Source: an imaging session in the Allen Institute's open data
# Motor cortex follows the winding down of a drink while its conditioned neuron idles

On paper, this mouse mastered a brain-computer interface. One neuron in her motor cortex was wired to a moving water port, and she collected water on 152 of 165 trials. Yet that neuron was quiet most of the time. Its resting glow lay so close to the trigger level that measurement noise did most of the pushing, and the port arrived at times the mouse barely controlled.

The session therefore shows what superficial motor cortex does when water comes almost for free, on an irregular schedule. The neighbouring cells were organised around drinking. The largest group peaked as steady licking broke up into stray licks, and stayed quiet after trials without a drink. Two other cells peaked a second after the water, and their response grew several-fold in half an hour, although they were not wired to the port.

## The circuit and the task

Layer 2/3 of motor cortex is a recurrent network that combines sensory and long-range input and feeds the deeper layers that command movement. The cells here lay 125 µm deep in the primary motor cortex of a female mouse nearly five months old. She carried the red calcium indicator jRGECO1a under the Thy1 promoter, which labels cortical pyramidal neurons (Dana and colleagues, PLoS One, 2018). She was also prepared for targeting noradrenaline neurons, but nothing identifies these signals as noradrenergic, and I treat them as cortical.

Nineteen hand-picked sites were imaged about 19 times a second. Fifteen were roughly the size of cell bodies. Four were much smaller and may be dendrites or parts of cells, though I call all of them cells. Responses are given as a percentage of resting brightness, usually relative to the level while the mouse waited for the port.

The mouse sat head-fixed in a tube, so there was no running. Each trial began with the port withdrawing and a tone. Whenever the chosen cell, the conditioned neuron, was brighter than a threshold, the port could step closer. Nine steps within 10 s brought it into position, and a lick then released water. A typical drink was 17 steady licks over 2.6 s, ending at the first half-second pause. The next trial began about 4 s after the water, or later if the conditioned neuron stayed above threshold. Sixteen warm-up trials, during which the threshold was adjusted, preceded the 28-minute run described here.

Published work on this task also sets the threshold near the cell's usual brightness, but uses the green indicator GCaMP6s. There the conditioned neuron roughly doubles its response within 40 trials, trials get shorter, and most neighbours change little (Daie and colleagues, bioRxiv preprint, 2026). This session went differently.

## The cells fire in rare, brief, mostly private bursts

The median cell produced 3.1 detectable calcium transients a minute, with a range of 1.6 to 7.0, and stood clearly above its noise about 5% of the time. A typical transient raised brightness by about 40%. Each cell's largest reached 80 to 185%, and large transients fell by half in 0.2 to 0.3 s. Intervals between them were about as irregular as in a random process, with a coefficient of variation of 0.97. Downward deflections of the same size were rare, under 4% as frequent, so few of these events were noise.

Cells seldom fired together. The median correlation between pairs was 0.04 and the highest was 0.28, so no site was an obvious duplicate of another. Noise lowers these correlations, and it also hides small events. The transients are probably bursts of several spikes, as expected of pyramidal cells that inhibition holds below threshold most of the time.

## The conditioned neuron contributed little, and fading made the task harder

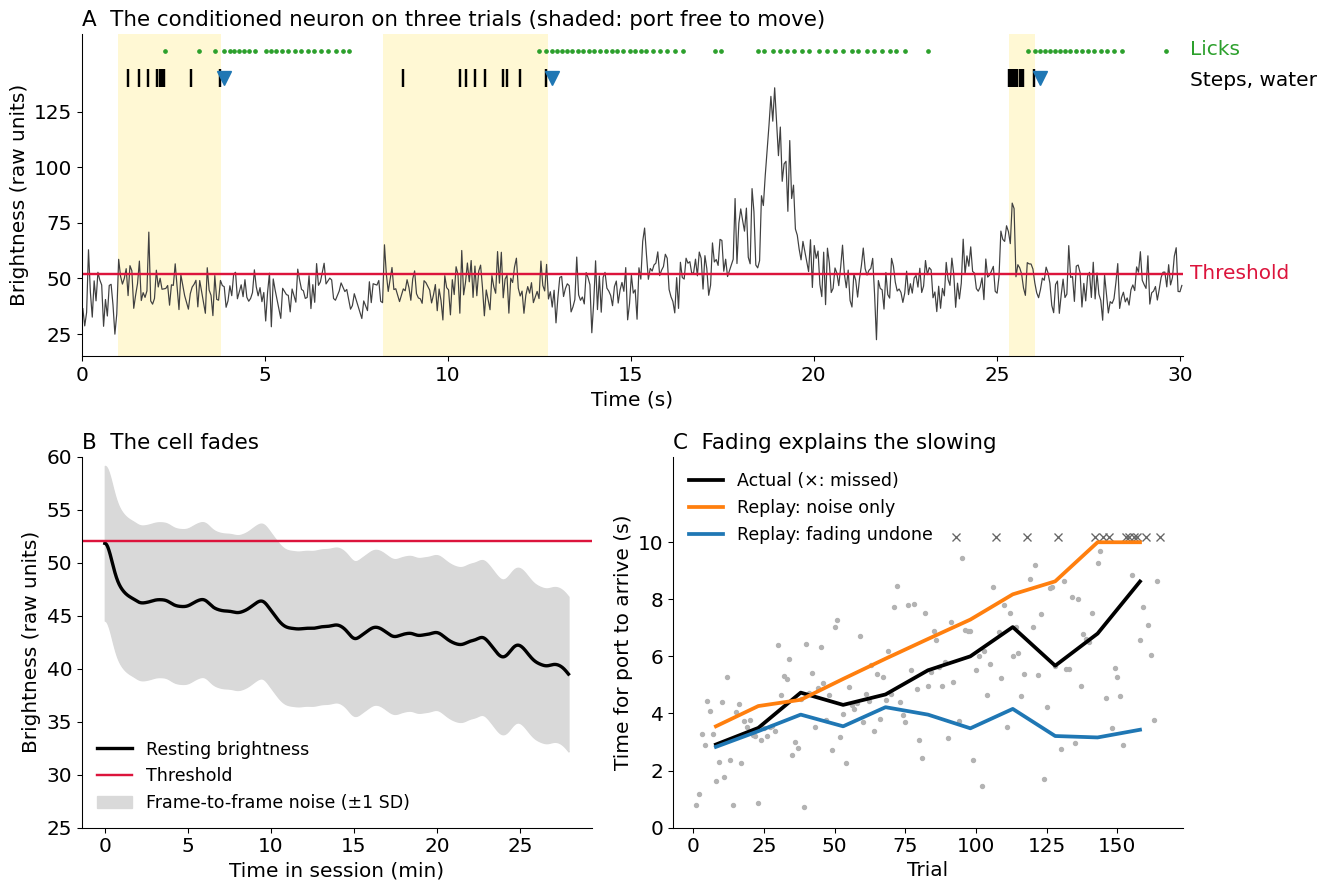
The conditioned neuron did control the port. Steps followed its brightness by about a third of a second and followed no other cell. Replaying its signal through the stepping rule reproduced the arrival times of individual trials, with a correlation of 0.92.

However, for most of the run the threshold lay only about one standard deviation of noise above the resting level, and single noisy frames were enough to trigger steps. Only 21% of steps came during a detectable transient, and 96 of the 152 rewarded trials had no such step. Panel A shows two trials carried largely by flicker and a third finished by a real burst. The cell's biggest burst fell between trials and earned nothing. A simulated silent cell with the same resting brightness and noise won 136 of 165 trials, or 107 with a more cautious estimate of the resting level.

Performance then worsened. Between the first and last 33 trials, the median time for the port to arrive rose from 3.4 to 7.5 s, counting misses as 10 s, and successes fell from 33 to 24. This looks like a mouse losing interest, but she took the water every time the port arrived, a median of 0.09 s later. The cause was a fading signal. The conditioned neuron dimmed by 12%, as did the median cell, probably through bleaching. The share of its frames above threshold fell from 27% to 11%. With the dimming undone, the replayed neuron won all 165 trials and took only 3.2 s at the end.

The neuron showed little sign of learning. It fired 3.1 transients a minute while the port could move and 3.8 at other times, and its activity in the first 2 s of a trial did not grow. It did brighten by 7% just before the port arrived, but any signal that triggers an event must peak before it. The same signal shifted in time and replayed gave as large a rise.

Two observations leave room for some control. The true timing of the signal brought the port about 0.2 s sooner than shifted versions did, a margin that chance could produce. The cell's transients also numbered 26, 28 and 40 in successive thirds of the run. Neither establishes learning. A likely reason for its absence is that reward hardly distinguished bursts from silence, which leaves a reinforcement mechanism little to strengthen.

## The neighbours form a sequence around drinking

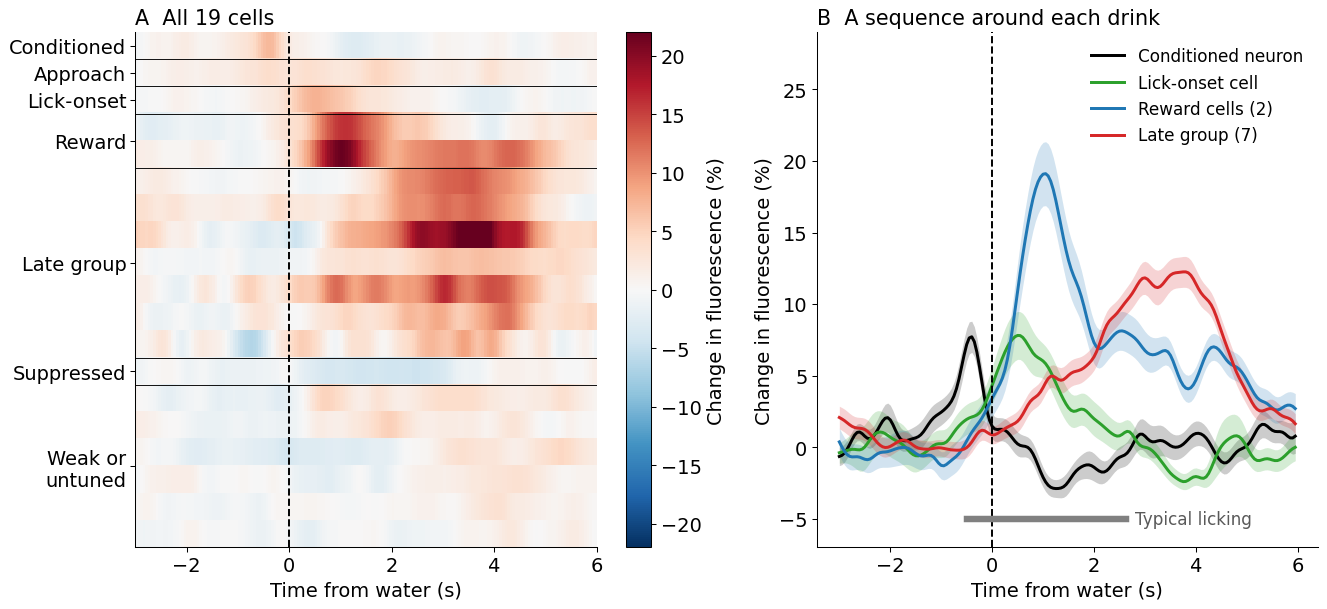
Most of the other 18 cells, 12 to 15 depending on the test, changed their activity around the water more than chance allows. Almost all of that change came after the port had arrived, when it could no longer help to earn anything. One cell rose marginally from the final approach onwards, and one was suppressed by about 4% during drinking.

Ten others took turns. A lick-onset cell peaked at 8%, half a second after the water. It followed the first lick more closely than the water, and was already active during dry licks when the mouse started early. Two cells, which I call reward cells for their timing, peaked at 19% about 1 s after the water. Neither responded to water alone. One gave 3% during early dry licks and 14% once the drop came, but reached 20% at stray licks after the drink. The other responded to the early dry licks too. Last came a late group of seven cells, which was most active 3 to 4 s after the water.

These smooth averages hide unreliable parts. The best late cell fired a detectable transient around the end of 60% of drinks, and the other six on 9 to 35%. On average two of the seven took part, and at least one did on 87% of drinks. Task events and licks predicted at most 12% of any cell's fluctuations on held-out trials, noise included. Brain motion, sampled only once a second, predicted at most 4%.

The sequence probably reflects inputs about successive stages of a mouth movement, each recruiting a changing subset of the cells that receive it. The group therefore reports the stage of a drink more dependably than any member does.

## The late group fires as steady licking breaks up

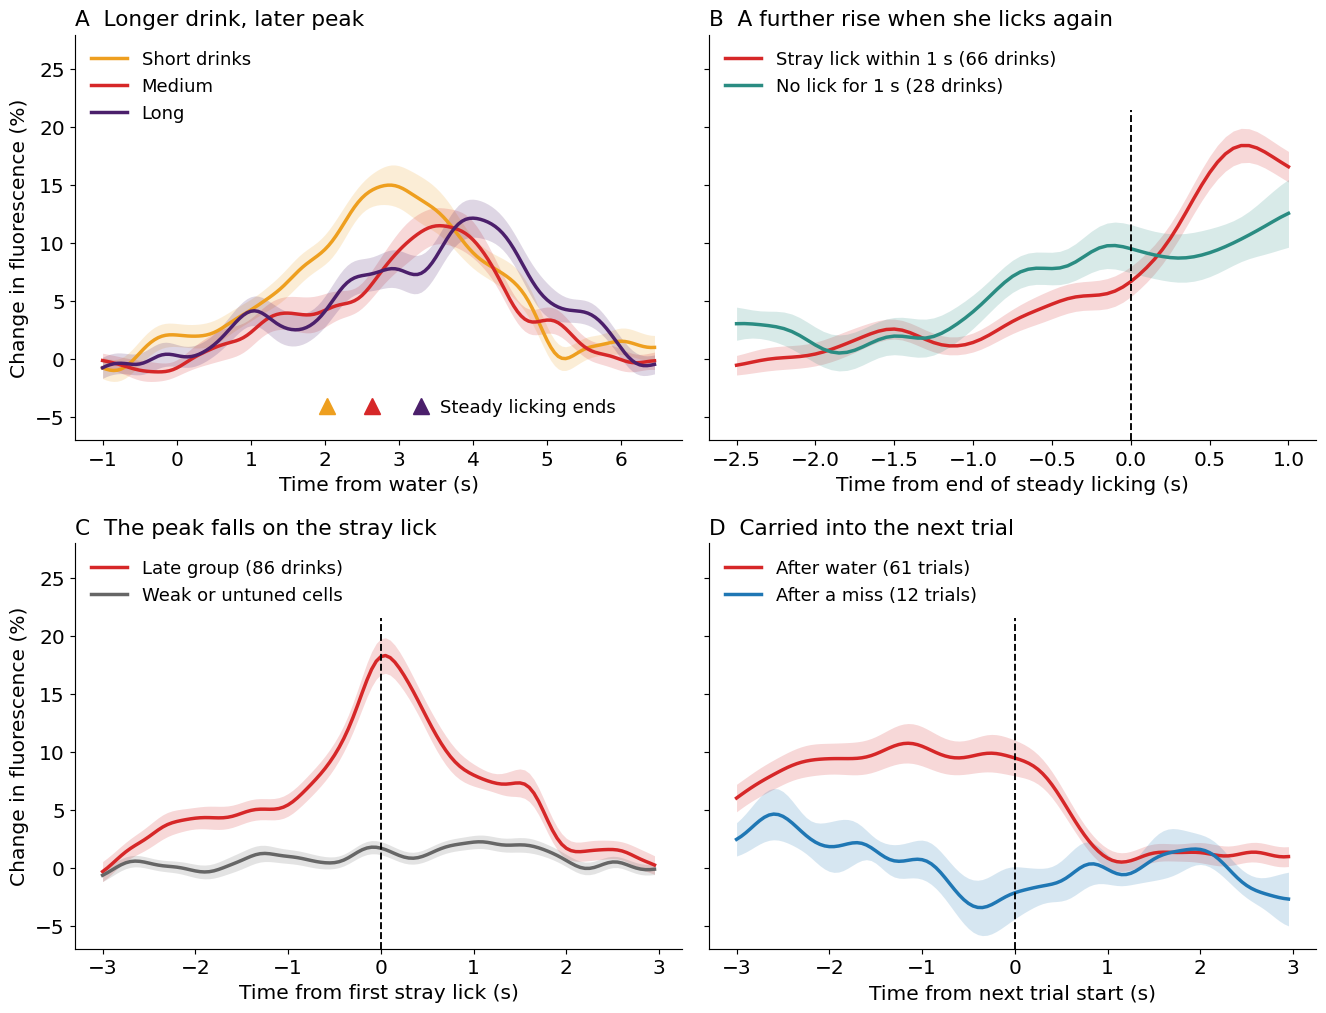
Activity that builds a few seconds after reward could be a timer started by the water, preparation for the next trial, or a response to finishing the drink. The mouse separated these by drinking for different lengths of time. When steady licking ended 2.0, 2.6 or at least 3.3 s after the water, the late group peaked at about 2.9, 3.6 and 4.1 s. Most long drinks ran into a brief gap in the lick record between trials, but the shift held without them. The group reached 15% about 0.7 s after steady licking ended, with half of the rise coming beforehand, as licking slowed. Its rise across that moment was about twice what it would be if drink lengths were swapped between neighbouring trials (p < 0.001). Taken singly, only two of the seven cells were clearly locked to it.

The tongue had often not finished, however. After 86 of 150 drinks the mouse made further stray licks, the first typically 0.76 s after the rhythm broke, and the group peaked on that lick, at 18%. It averaged 17% when such a lick came within a second, and stayed near 10% when none did (p = 0.002). The first lick of a trial did not recruit it.

The two kinds of site behaved differently. The four small ones, all in this group, carried the link to stray licks, giving 19% with one and 8% without. The three ordinary cell bodies rose either way, from 5% to 14% or 12%, so they are the better evidence for a signal that the drink has ended. The six weakly tuned cells rose by only about 2%. Discounting shared background fluorescence and brain motion left a peak of 13% after steady licking, so a general brightening of the tissue does not explain it.

Other work shows that stopping has its own neural signature. Cerebellar Purkinje cells ramp before a licking bout ends as well as before it begins (Gaffield and colleagues, eLife, 2022). Such a signal could reach motor cortex through the thalamus. The late cells might instead help to shape single tongue movements once the automatic rhythm lapses, or accompany swallowing or a shift of posture. Only tongue contacts were available here, so these mechanisms remain guesses.

## The tail of a drink carries into the next trial

Because drinks ended shortly before the next trial, the late group was usually still active when that trial began. In the final second before the port withdrew, it stood about 10% above its waiting level if the previous trial had delivered water. After a miss it stood at −1%. The comparison covers the same part of the session, with 61 trials after water and 12 after misses (p = 0.0009). The difference was gone about a second into the new trial. Misses are an imperfect test, since they lacked a nearby port and a drink as well as water, and the next trial followed within 1.4 s.

This matters because neurons active before the trial are where Daie and colleagues found learning-related changes in connectivity to be concentrated. They describe activity that rises after reward and persists until the next trial, resembling movement preparation. The late group has that average shape. In this mouse, however, its peak was timed by the preceding drink, and it did not precede every trial.

The activity could last. In 15 unusually long pauses, including warm-up trials, the group was still about 10% brighter just before the port withdrew than afterwards. But the mouse licked on and off during most of those pauses. After the eight drinks in the main run that left no recorded lick in the final 2 s, the group had sunk to 3% with the port still near, against 11% after the rest (p = 0.008).

The simplest reading is activity that fades within about 2 s unless further licks renew it. It did not predict the speed of the next trial (rank correlation −0.03), although with noise driving the port it had little chance to. It could still serve as a starting condition for learning in sessions where the conditioned neuron's firing matters.

## Abrupt water is followed by a larger response

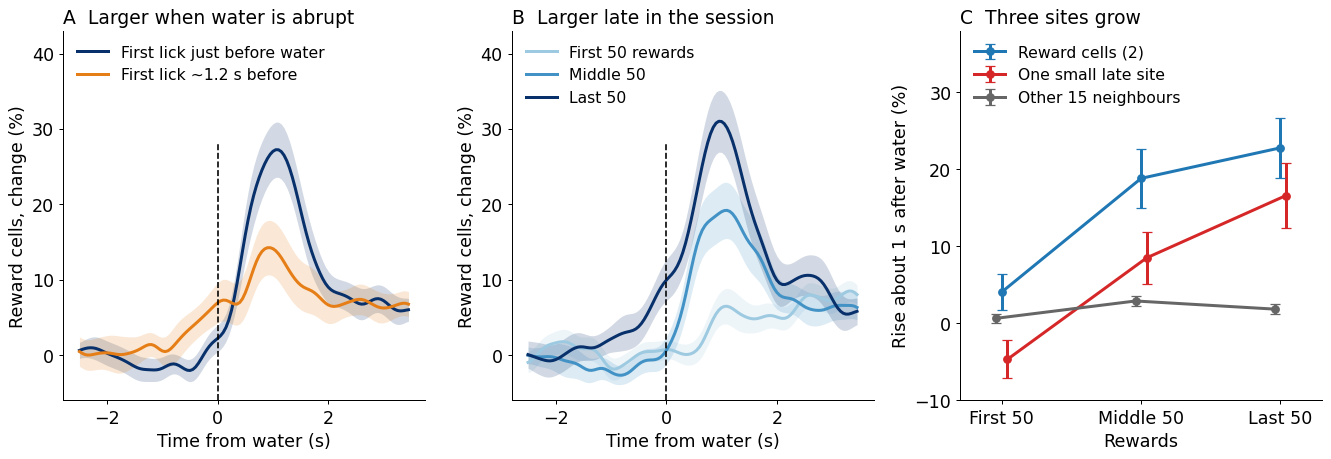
The port's last steps sometimes came in a rush and sometimes dragged. The mouse usually began licking one or two steps early, and touched the port before it was in position on 88% of rewarded trials. The interval from first lick to water therefore varied.

In the third of trials where water came soonest, about 0.14 s after the first lick, the reward cells averaged 21% over their response. In the middle third they averaged 12%, and where she had first touched the port about 1.2 s earlier, 11% (rank correlation across trials −0.30, p = 0.0002). She licked equally in each case, about ten times in the 1.6 s after the water. Nor had the response merely moved earlier with the first lick, because it was also smaller when measured from that lick. First contact was what counted, since the length of unbroken licking before the water gave no reliable effect.

About a third of the 18 neighbours showed the same preference, and it was as consistent in the average of the other cells as in the reward pair. Abrupt water also tended to follow stronger activity in the conditioned neuron, so the circuit may already have been in a different state. Allowing for that activity and for brain motion weakened the correlation to about −0.2.

That pattern suggests a broad signal of surprise or arousal more than a specialised calculation in two cells. Noradrenaline axons are known to carry visuomotor prediction errors to motor cortex (Jordan and Keller, eLife, 2023), which makes them one candidate. A startled body movement would fit equally well.

## The response after water grew in a few cells that earned nothing

The reward cells changed markedly over the session. Their rise above the level just before water was 4% over the first 50 rewards, 19% over the next 50 and 23% over the last 50 (rank correlation with time 0.32, p < 0.0001). They burst on more trials. One went from a transient after 16% of rewards to 48%, and the other from 12% to 36%. Their average activity while the mouse waited stayed flat.

One small site in the late group gained as much at the same moment after water, going from −5% to 17%. The other 15 neighbours changed little on average, from 1% to 2%. The late group's peak at the end of the drink went from 15% to 11%, and the lick-onset cell from 8% to about 3%. Drinks shortened from 2.8 to 2.3 s. The pair's growth remained after allowing for waiting time, lick timing, drink length and brain position.

Each reward cell alone is less convincing. The one that grew most was the only cell whose resting brightness increased, by 10%, so a small shift of focus may have favoured it. The other dimmed like its neighbours and still grew, but its trend was no longer significant once behaviour and motion were allowed for. The two also fluctuated together from reward to reward, with a correlation of 0.34, which suggests a shared input.

One guess is that this input strengthened as fading made water slower and less certain. If so, it tracked conditions over minutes. Neither a long wait on the current trial nor a miss on the previous one detectably enlarged the response. Growing satiety, or a gradual change in how the mouse moved while drinking, could produce the same trend.

## What this session adds

These are 19 selected sites in one mouse, whose earlier training is unknown, so the fractions are not a census of motor cortex. Within those limits, the session shows a patch of layer 2/3 that follows the start, the middle and the ragged end of a drink through sparse and unreliable bursts. Its activity before a trial carried the tail of the previous drink, and the response of a few cells after water grew without any clear learning by the conditioned neuron. Activity that looks like preparation, and change that looks like learning, can both appear in a circuit whose firing has little influence on the reward.

